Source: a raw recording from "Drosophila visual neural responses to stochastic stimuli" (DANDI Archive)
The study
The authors image neurons of the motion-detection circuit in the optic lobe of living fruit flies by two-photon microscopy during visual stimulation. They alter ion channel expression in single cell types to ask how the timing of excitatory and inhibitory inputs sets the speed tuning of motion detection. Mi1 is a medulla neuron that excites the direction-selective T4 cells.

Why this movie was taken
It is one recording of many, collected to measure the responses of individual cell types with and without manipulation. This is a female control fly (Mi1_ArcLD, no manipulation listed). The single panel shows fluorescence of the voltage indicator ArcLight in Mi1 neurons (930 nm excitation); it dims slightly on depolarisation, and changes may be too small to see. The clip covers 0 to 59.69 s in 195 frames, each the average of 4 raw frames (about 0.31 s apart at the stated 13 Hz; the file's series header says 3 Hz, taken to be an error). It is an excerpt (raw frames 3193-3972 of 8498), smoothed, at fixed contrast. Frames appear already motion-corrected, which can leave black margins and jumps; bleaching is uncorrected. Stripes or uniform flicker are probably stray stimulus light. The stimulus during the clip, scale and orientation are not recorded.

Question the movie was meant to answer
How does the membrane voltage of unmanipulated Mi1 neurons vary over time during visual stimulation, if visibly at all?

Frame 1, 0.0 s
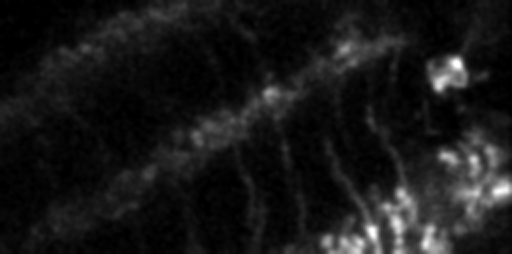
Mi1 neurons are columnar cells of the fly medulla, about one per visual column, so together they map the visual field. Each extends a neurite through the medulla and arborises mainly in layers M1, M5 and M9/10. From other work, light increments reduce glutamate release from L1, which relieves inhibition of Mi1. Mi1 then depolarises, largely in a graded way, and releases acetylcholine onto T4 dendrites in M10. How quickly its voltage rises and decays helps set T4 speed tuning, so this unmanipulated fly provides the normal reference.

Here ArcLight marks the cells' membranes: thin, roughly parallel neurites link a continuous band of fine arbors to swollen, bright varicosities, and a second, fainter band lies beyond. These are probably separate Mi1 arbor layers in neighbouring columns, but with orientation unrecorded I cannot assign each to M1, M5 or M9/10. The isolated compact profile beyond the band's end could be a cell body or a cut arbor.

The cells look intact, but one frame cannot reveal whether they are at rest or responding. The brighter varicosities probably hold more labelled membrane or lie better in focus; they need not be hyperpolarised. Depolarisation would have to appear later as slight dimming within the same arbor.

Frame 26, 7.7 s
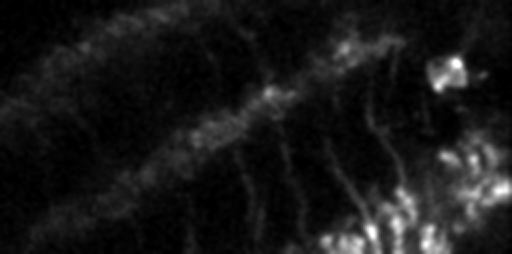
Mi1 membrane voltage shows no clear response over these 7.7 s. ArcLight in the compact profile is flat, while the arbor tiers brighten slowly by about 1 to 4% (the varicosities farthest from the profile most), with no dimming that would indicate depolarisation. If this were voltage it would be a slight hyperpolarisation of arbors but not of the profile; a slow change in focus could do the same. This does not mean the cells are silent. In other work, Mi1 calcium rises transiently at light onset and then settles on a plateau [PMC13211874], while ArcLight usually changes by only a few percent. Averaging over about 0.3 s would blunt the transient part, and neighbouring columns may view different contrasts, so their signals need not coincide.

Faint neurites also run between the middle band and the dimmer far band, one traceable almost to the middle band. They are close to the photon noise, so their appearance in single averages varies by chance and growth need not be invoked. Their continuity supports three arbor tiers on the same columnar cells, making the middle band plausibly M5, though which outer tier is M1 remains unclear.

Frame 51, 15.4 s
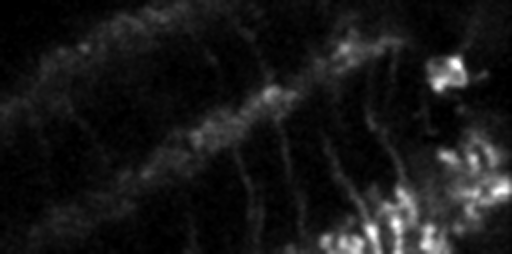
Mi1 neurons show no dimming in these 7.7 s that would indicate a shared depolarisation. Instead all arbor tiers and the compact profile are a few percent brighter in ArcLight at about 9 to 12 s than at the start of the clip (3% for the varicosities nearest the profile and for the profile itself, 5 to 8% for the other tiers). The profile and middle band lose much of that gain by 15.4 s, while the varicosities keep it. Brightening would mean slight hyperpolarisation if it were voltage. A slow change in focus or excitation could produce the same, and a shared change this small cannot separate them.

The apparent break and repair of one neurite between 11.7 and 15.4 s is what photon noise does to so faint a process.

If the stimulus is a stochastic one, as in the study's title, light increments and decrements would probably drive Mi1 briefly up and down around its resting level, and these would largely cancel in each average. Revealing them would require averaging the signal from each arbor relative to stimulus timing. There is no sign of bleaching so far.

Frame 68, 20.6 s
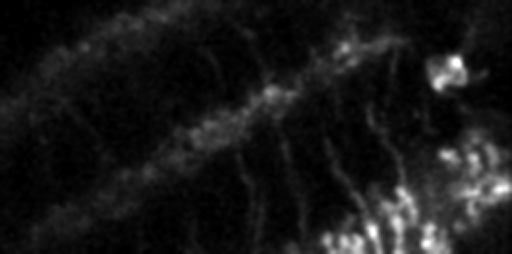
Mi1 neurons show no further membrane voltage change that stands above the noise. From 15.4 to 20.6 s the compact profile and the middle arbor band stay level within about 1%, and the varicosities within about 3%, with no dimming that spreads along a column.

The thin neurite nearest the band's end looks interrupted in some averages and complete in others. Its signal rises and falls independently from one 0.3 s average to the next and independently of its neighbours, as expected when few photons are collected from so little membrane. Neither a voltage change nor a focus shift is needed to explain it.

Mi1 signals mainly by graded potentials, which probably spread along its short neurite with modest loss, so a real depolarisation should dim several arbor tiers of one column together. Nothing of that kind appears. The cells therefore probably remain near a stable average potential, with any light-driven swings too small or too brief to see in these averages. This does not show whether the stimulus is on.

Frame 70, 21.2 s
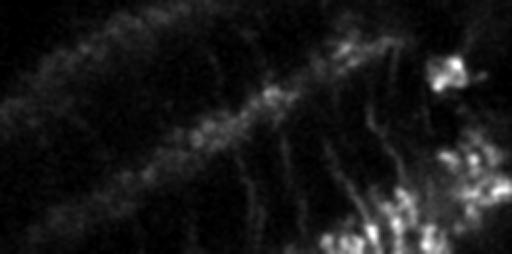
The Mi1 neurons show no resolvable change in membrane voltage over these 0.6 s. The curved outer loop of the varicosity cluster nearest the compact profile keeps the same ArcLight signal through 21.2 s. The central and the brightest varicosities each dip by about 4 to 5% at 20.9 s and return at 21.2 s. Such single steps are close to the 3 to 4% by which these small patches of membrane fluctuate between averages anyway, and the compact profile does not follow them.

The thin neurites again look clearer in one average and fainter in the next, without neighbours following one another in any consistent way. With so few photons from each, this is expected by chance.

A depolarisation reaching the arbors of a column should dim ArcLight by a few percent in several tiers and stay for longer than one average if the light change that caused it lasts. A small or very brief response could still lie beneath the noise.

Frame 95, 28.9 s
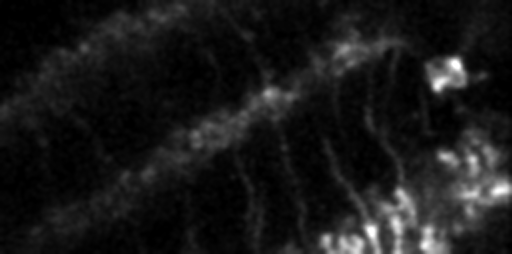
All Mi1 arbor tiers and the compact profile brighten together late in this interval. From about 25 s to 28.9 s ArcLight is roughly 2 to 6% above its level at 21 to 23 s: about 5% in the compact profile, the middle band and the varicosities nearest the profile, and about 3% in the farther varicosities. A change in all three tiers and the profile at once is what a shared hyperpolarisation of these columns would look like, since ArcLight brightens as the membrane becomes more negative. It is also what a slow tissue shift toward better focus, or a small rise in excitation, would produce. The arbors drift slowly sideways over the same seconds, which makes movement at least as likely, and without stimulus timing the causes cannot be separated.

The changing length of the central varicosity and the varying clarity of thin neurites follow no consistent trend and are probably photon noise.

Several fine neurites run between the middle and far bands, strengthening the case that columnar Mi1 cells link these tiers.

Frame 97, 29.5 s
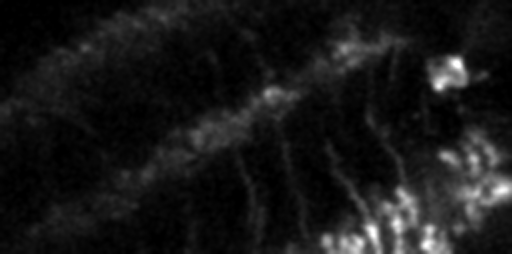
The shared brightening of the Mi1 arbors ends abruptly over these 0.6 s. The compact profile and far band fall by about 5% and 8% between 28.9 and 29.2 s, and the middle band and most varicosities nearest the profile follow by 29.5 s. If this were voltage it would be a depolarisation reaching all tiers of these columns within a fraction of a second. But the whole field steps sideways at 29.5 s, and an average that mixes two positions blurs small outlines, which explains why the brightest varicosity looks broader.

Movement is therefore the likelier cause, or at least part of it: the brightening built up while the tissue was drifting and ends as its alignment changes. A light response or a change in excitation remains possible, because a fall of about 5% lies within what ArcLight could report. The record of the stimulus that could decide this is missing.

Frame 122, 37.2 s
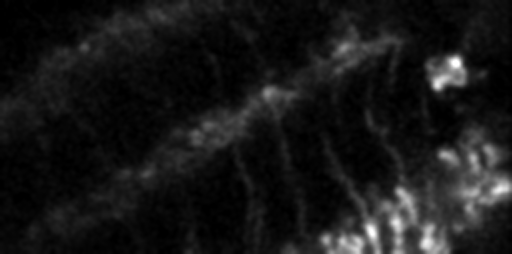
The Mi1 neurons settle to a lower ArcLight level after 29.5 s, close to that of the first seconds for the compact profile and the middle band. The varicosities nearest the profile instead keep declining, the brightest by about 10% from its level before 29 s. A loss confined to one cluster, while other tiers hold, fits a slow local focus or position change better than a depolarisation of whole columns, though a local one is not excluded.

The field now jumps back and forth sideways between two positions less than one scan point apart. Such steps are probably made by the motion correction as it follows a brain that drifts only slowly, so they do not show sudden tissue movement.

At 37.2 s all tiers are low at once: by 4 to 9% in the bands, 3 to 4% in the varicosity clusters and only about 1% in the profile. This is the best candidate so far for a brief shared depolarisation, but it is small, and one time point cannot establish it.

The two close strands below the middle band are both present throughout; whether they look separate varies with noise.

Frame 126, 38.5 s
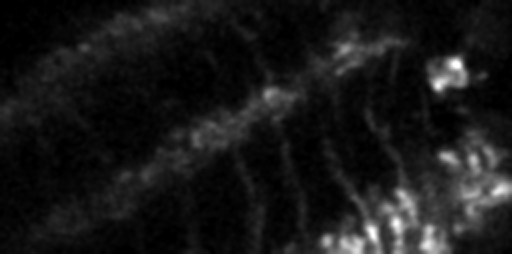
The slight shared weakening of the Mi1 arbors at 37.2 s reverses within about a second. The middle band and its bright spot remain low at 37.5 s and are back at their usual ArcLight level from 37.8 s, as is the far band. A depolarisation of a few percent lasting under a second would look like this, and so would a brief change in focus or excitation. A single small dip without stimulus timing is not a convincing response.

The varicosities nearest the compact profile recover less. They stay about 3% below their average for the clip so far, the brightest of them further below, continuing their slow local decline, while the compact profile keeps its signal throughout.

Thin neurites below the middle band differ in clarity between these averages by no more than photon noise predicts, so they say nothing about voltage or focus. The two close strands there look like one at 38.5 s for the same reason.

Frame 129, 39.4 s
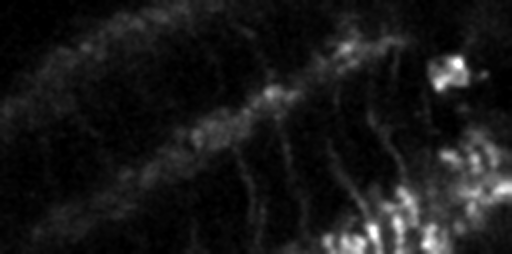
The Mi1 neurons hold a steady average membrane voltage over this 0.9 s, with no dimming shared along a column. The compact profile keeps its ArcLight signal within 1%, and the other tiers vary by no more than their usual scatter between averages. The brightest varicosity starts high at 38.8 s and is about 6% lower by 39.4 s, but no other tier follows it consistently, so this is not a column-wide depolarisation.

The process that looked single at 38.5 s resolves into two close strands again. Averaging over the frames up to here shows both strands all along, so they are two real processes that noise sometimes blurs together. The fainter one can be followed as a separate thread beside the other without a visible junction, which favours neighbouring Mi1 neurites over a branch. Growth could not make them merge and separate within a second.

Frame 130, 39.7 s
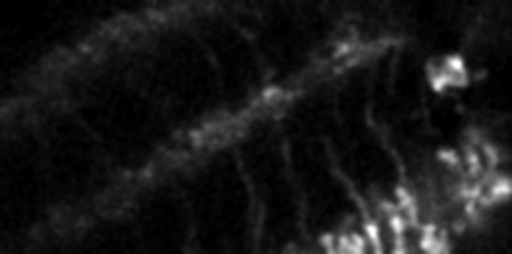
The Mi1 neurons show no resolvable change in membrane voltage over this 0.3 s. The compact profile keeps its ArcLight signal, and the other tiers differ from the previous average by no more than noise. The field steps sideways again, as it has repeatedly since 29.5 s. That is probably the alignment choosing between two neighbouring positions rather than a new movement of the brain.

A curved neurite between the middle and far bands, barely detectable at 39.4 s, can be followed for much of its course at 39.7 s. It has been present in earlier averages and is faint enough that photon noise decides when it shows. Its course still adds to the evidence that columnar Mi1 cells link these two tiers.

The two close strands below the middle band seem to meet at their upper end in this average, but over longer stretches they stay apart, so this is weak evidence for a branch.

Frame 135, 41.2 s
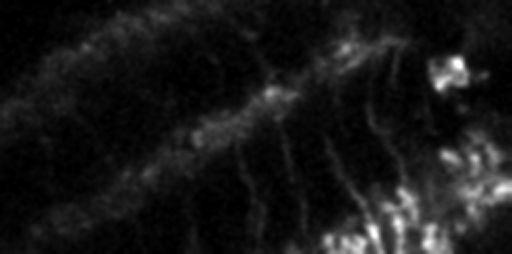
The Mi1 neurons keep a steady average membrane voltage over these 1.5 s. The compact profile stays within about 1% of its usual ArcLight signal, and no tier shows a dimming that lasts. The far band and the band's end are about 3% below their averages at 40 to 41.2 s, which is hardly more than their scatter.

The curved neurite between the middle and far bands looks fragmented from 40.3 s, while one below the middle band becomes traceable up to the band's bright spot. Neither change exceeds what photon noise produces in such faint processes, so their opposite course does not show tissue tilting or moving in depth. The second neurite's continuity supports its joining the middle arbor tier to the varicosities, as expected of a columnar Mi1 cell.

Brief, graded responses below a few percent could still lie beneath this noise.

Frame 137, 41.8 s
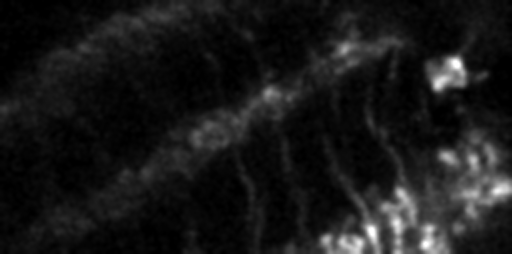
The Mi1 arbors and the compact profile begin to brighten slightly together in these 0.6 s. ArcLight in the profile, the two bands and the farther varicosities is up to about 5% above its level at 40 to 41.2 s. If this were voltage it would be a small shared hyperpolarisation; two time points cannot establish it, and focus or excitation could do the same. The sideways step by 41.8 s is another of the alignment steps seen since 29.5 s.

The neurite entering the central cluster is sharp at 41.5 s and softer at 41.8 s, and part of the curved neurite is visible again at 41.8 s, both within photon noise.

A faint process extends from the compact profile toward the outside of the arbor field, besides the short one at its side. Averaging over earlier frames shows that both have been there all along. Such processes would suit either a cell body with its neurite or a cut arbor, so its identity remains open.

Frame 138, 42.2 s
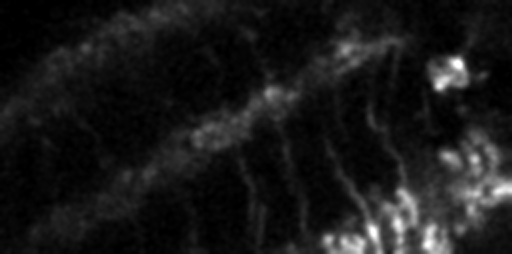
The Mi1 arbors stay slightly bright as a group: by 42.2 s the middle band, far band and farther varicosities are 4 to 5% above their clip average in ArcLight, and the brightest varicosity nearest the compact profile has risen as well. The profile itself is back at its average in this frame. This would be a slight hyperpolarisation if it were voltage, but focus or excitation could produce it equally.

The changed outline of the brightest varicosity and the rounder central one come with another sideways step in alignment, which redistributes signal between neighbouring membranes. Thin neurites vary only within photon noise.

Below the middle band, the two close strands separate again. They run side by side without a visible junction, as they do when earlier frames are averaged. This weakens the branch reading from 39.7 s and makes two neighbouring Mi1 neurites the more likely explanation.

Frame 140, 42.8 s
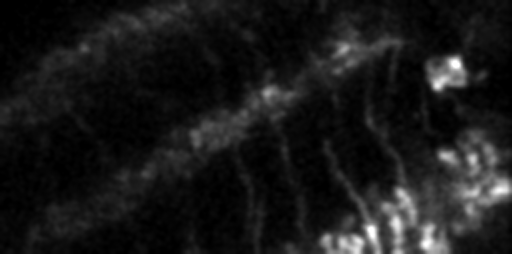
The shared brightening of the Mi1 arbors peaks in these 0.6 s. By 42.5 to 42.8 s ArcLight is above its level at 40 to 41.2 s in every tier: about 4% in the compact profile and the middle band, 6 to 7% in the varicosity clusters, and about 10% in the far band and at the band's end. Brightening is the direction of hyperpolarisation, and its presence in all tiers would fit graded voltage spreading through columnar cells. But it resembles the slow rise at 25 to 28.9 s, which ended with a shift in alignment, so tissue movement or excitation remains at least as likely.

The thin neurite beside the compact profile and the profile's short side process vary in opposite directions, yet each by no more than photon noise allows, so they do not argue for either cause.

The faint link from the underside of the profile to a nearby spot is real, since earlier frames averaged together show it too. Insect neuron cell bodies usually give off a single neurite, so if these several processes truly belong to the profile, a cut arbor becomes more likely; passing neurites could mimic this.

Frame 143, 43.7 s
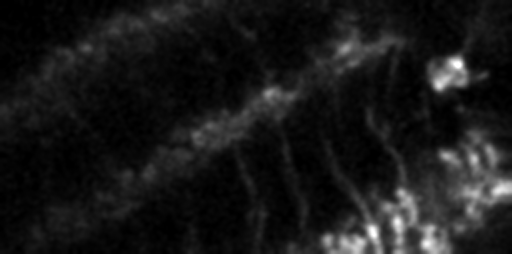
The shared brightening of the Mi1 arbors subsides over this 0.9 s. The compact profile, the middle band and both varicosity clusters return toward their usual ArcLight level by 43.7 s, while the far band and the band's end remain about 4% high. So the whole episode lasted roughly two seconds. A brief hyperpolarisation and recovery would look like this, but so would a passing change in focus, and the tiers do not fall in step.

The curved neurite between the middle and far bands weakens from 43.1 s to 43.7 s, to about two thirds of its usual contrast. This loss persists over three averages and exceeds photon noise. It is far larger than ArcLight's few percent and is confined to one process while the far band stays bright, so the neurite probably left the plane of focus.

The faint link beneath the compact profile is invisible here, which at such low signal does not mean it has gone. The two close strands below the middle band still look like separate neighbouring neurites.

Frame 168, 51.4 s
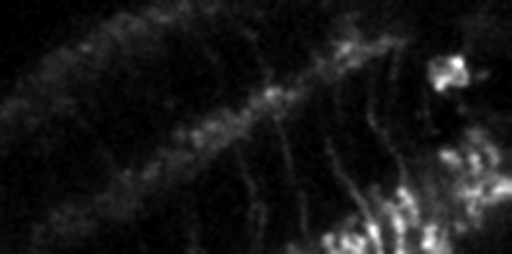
Mi1 neurons return to their usual average ArcLight level by 44 s and hold it for most of these 7.7 s, with one brief exception. At 45.8 s every tier and the compact profile are 5 to 9% low in a single average, and all are back by 46.1 s. A depolarisation shared by all columns could do this, but the tissue also moves across its usual drift direction just before, so movement is the likelier cause.

The varicosities nearest the profile do not hold steady. The brightest is about 10% dimmer at 50 to 51.4 s than it was at 15 to 29 s, while the profile and the middle band are nearly unchanged. Bleaching should affect all labelled membrane, and depolarisation should reach the other tiers, so a slow change in how this cluster lies in the focal plane is the best explanation.

The curved neurite is at its usual contrast again from 44.3 s, so its loss at 43.7 s was temporary, as expected of a brief focus shift. Its path from near the far band almost to the middle band's bright spot supports the columnar Mi1 layout.

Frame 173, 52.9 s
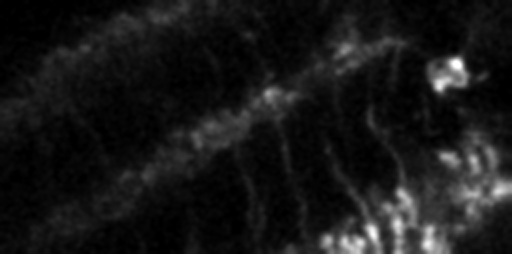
The Mi1 neurons keep a steady average membrane voltage over these 1.5 s, with no ArcLight dimming shared along a column. The compact profile and the middle band lie within 1% of their averages for the clip, and the farther varicosities are also close to theirs. The brightest varicosity nearest the profile remains about 6% low, continuing its slow local decline rather than responding now.

The curved neurite between the middle and far bands, the neurite entering the central cluster and the short one hanging from the band's end each look clearer in some averages than in others. None of these changes exceeds photon noise: the curved neurite, for example, is weak at 52.3 s but at its usual contrast by 52.9 s. Their differing course therefore shows neither a depth shift nor a voltage swing.

A graded response of less than about 3% in the larger structures, or a larger one shorter than an average, could still be present.

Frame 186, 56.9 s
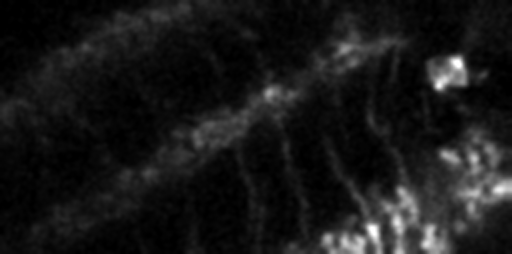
The Mi1 neurons show no depolarisation shared along columns over these 4 s: the compact profile, the middle band and the far band keep their ArcLight signal within about 1 to 2%. The varicosities decline further. The brightest is now about 15% below its level at 15 to 29 s, and the farther cluster has lost about 4% since 52.9 s. As the tiers joined to them by thin neurites stay level, and graded voltage should spread along such short processes with modest loss, a slow focus change across the varicosity tier explains this better than voltage or bleaching.

The upper stretch of the neurite entering the central cluster weakens by about 20% from 54 to 56.6 s, more than photon noise allows, while its lower course dims much less. It is clear again at 56.9 s. Graded depolarisation should not fade one stretch of a short neurite so strongly, so that stretch probably left the focal plane for about three seconds. Brief light responses of a few percent remain possible.

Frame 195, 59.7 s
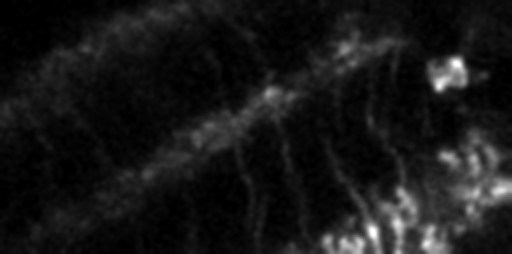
The Mi1 neurons end the clip without a depolarisation shared along columns: the compact profile, the middle band, its bright spot and the far band are within about 1% of their averages for the minute in ArcLight. The varicosities are dimmer. The brightest is about 15% below its level at 15 to 29 s, and the farther cluster about 7%. This is a gradual loss, not a final-frame event. Since the other tiers do not share it, it probably reflects a slow focus change rather than depolarisation or bleaching, although a local voltage change cannot be excluded.

The curved neurite again reaches from near the far band almost to the middle band's bright spot, fitting columnar cells that link these tiers.

Across the minute, these unmanipulated Mi1 cells show no large, sustained voltage shift common to all tiers. They do show small shared changes of about 3 to 6%: slow rises around 10, 25 to 29 and 42 to 43 s, and dips at 37.2 and 45.8 s. Any of these could include graded light responses, but movement is at least as likely. Only averaging relative to the stimulus could tell.

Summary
Mi1 neurons carry light-increment signals through the medulla. From other work, light relieves their glutamatergic inhibition, with GABAergic inhibition also contributing [PMC6845231]; they depolarise in a graded way and excite T4 dendrites in M10. The timing of this voltage helps set T4 speed tuning.

Here ArcLight marks Mi1 membrane in three tiers: a faint far band, a middle band (plausibly M5) and bright varicosities. Thin neurites linking them fit columnar cells, though which outer tier is M1 is unknown.

From 0 to 59.7 s the compact profile and both bands end within about 2 to 4% of their starting signal, so bleaching is slight. All tiers brighten together by a few percent around 9 to 12 s, 25 to 29 s and 42 to 43 s; the second rise ends abruptly by 29.5 s. They dip together at 37.2 s and, by 5 to 9%, in one average at 45.8 s. The varicosities nearest the profile decline after 29 s, the brightest by about 15%. The flicker of thin processes is mostly photon noise. Two lasted long enough to be real, probably as focus shifts: the curved neurite at 43.1 to 43.7 s and the upper part of another at 54 to 56.6 s.

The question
The movie answers this only partly. By eye, Mi1 voltage does not vary visibly. Measured, it shows no large, sustained shift shared by all tiers; a shared change of about 3 to 5% lasting a second would stand out in the larger structures. Changes of that size do occur, but they cannot be assigned to voltage. The slow brightening ended as the alignment of the field shifted, the dip at 45.8 s followed a small movement, and the lasting decline is confined to the varicosities and comes with a change in their shape. In another control fly, whole-field swings of 10% or more recur about every seven seconds. They are uneven across the arbors, so movement alone can probably produce larger changes than those seen here.

The movie cannot show how voltage follows the stimulus. Stimulus timing is not recorded, and brief graded swings could be lost in the 0.3 s averages. Measuring them would need raw traces from each arbor, corrected for motion and aligned to the stimulus.

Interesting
1. The varicosities carry roughly four to seven times the ArcLight signal of the lower middle band and the far band throughout. In two other control flies a beaded outer tier is also the brightest, which suggests a property of the cells rather than only focus. Denser Mi1 membrane or uneven indicator trafficking could explain it. A depth stack with a second membrane marker would separate these.

2. One process below the middle band consists of two close strands throughout. They run side by side without a visible junction, which favours neighbouring Mi1 neurites over a branch of one cell, though they might join outside this plane. Sparse or multicolour labelling, or tracing in a connectome, would decide.

3. The compact profile has a bright, uneven edge around a dimmer interior, and it keeps at least three faint neighbouring processes all through the clip: one at its side, one toward the outside of the arbor field and one beneath it. Membrane label around a cell body could look like this, but several processes favour a cut arbor, unless they only pass by. My confidence is low. A depth stack with a nuclear marker would identify it, and show whether its signal should be pooled with that of the arbors.

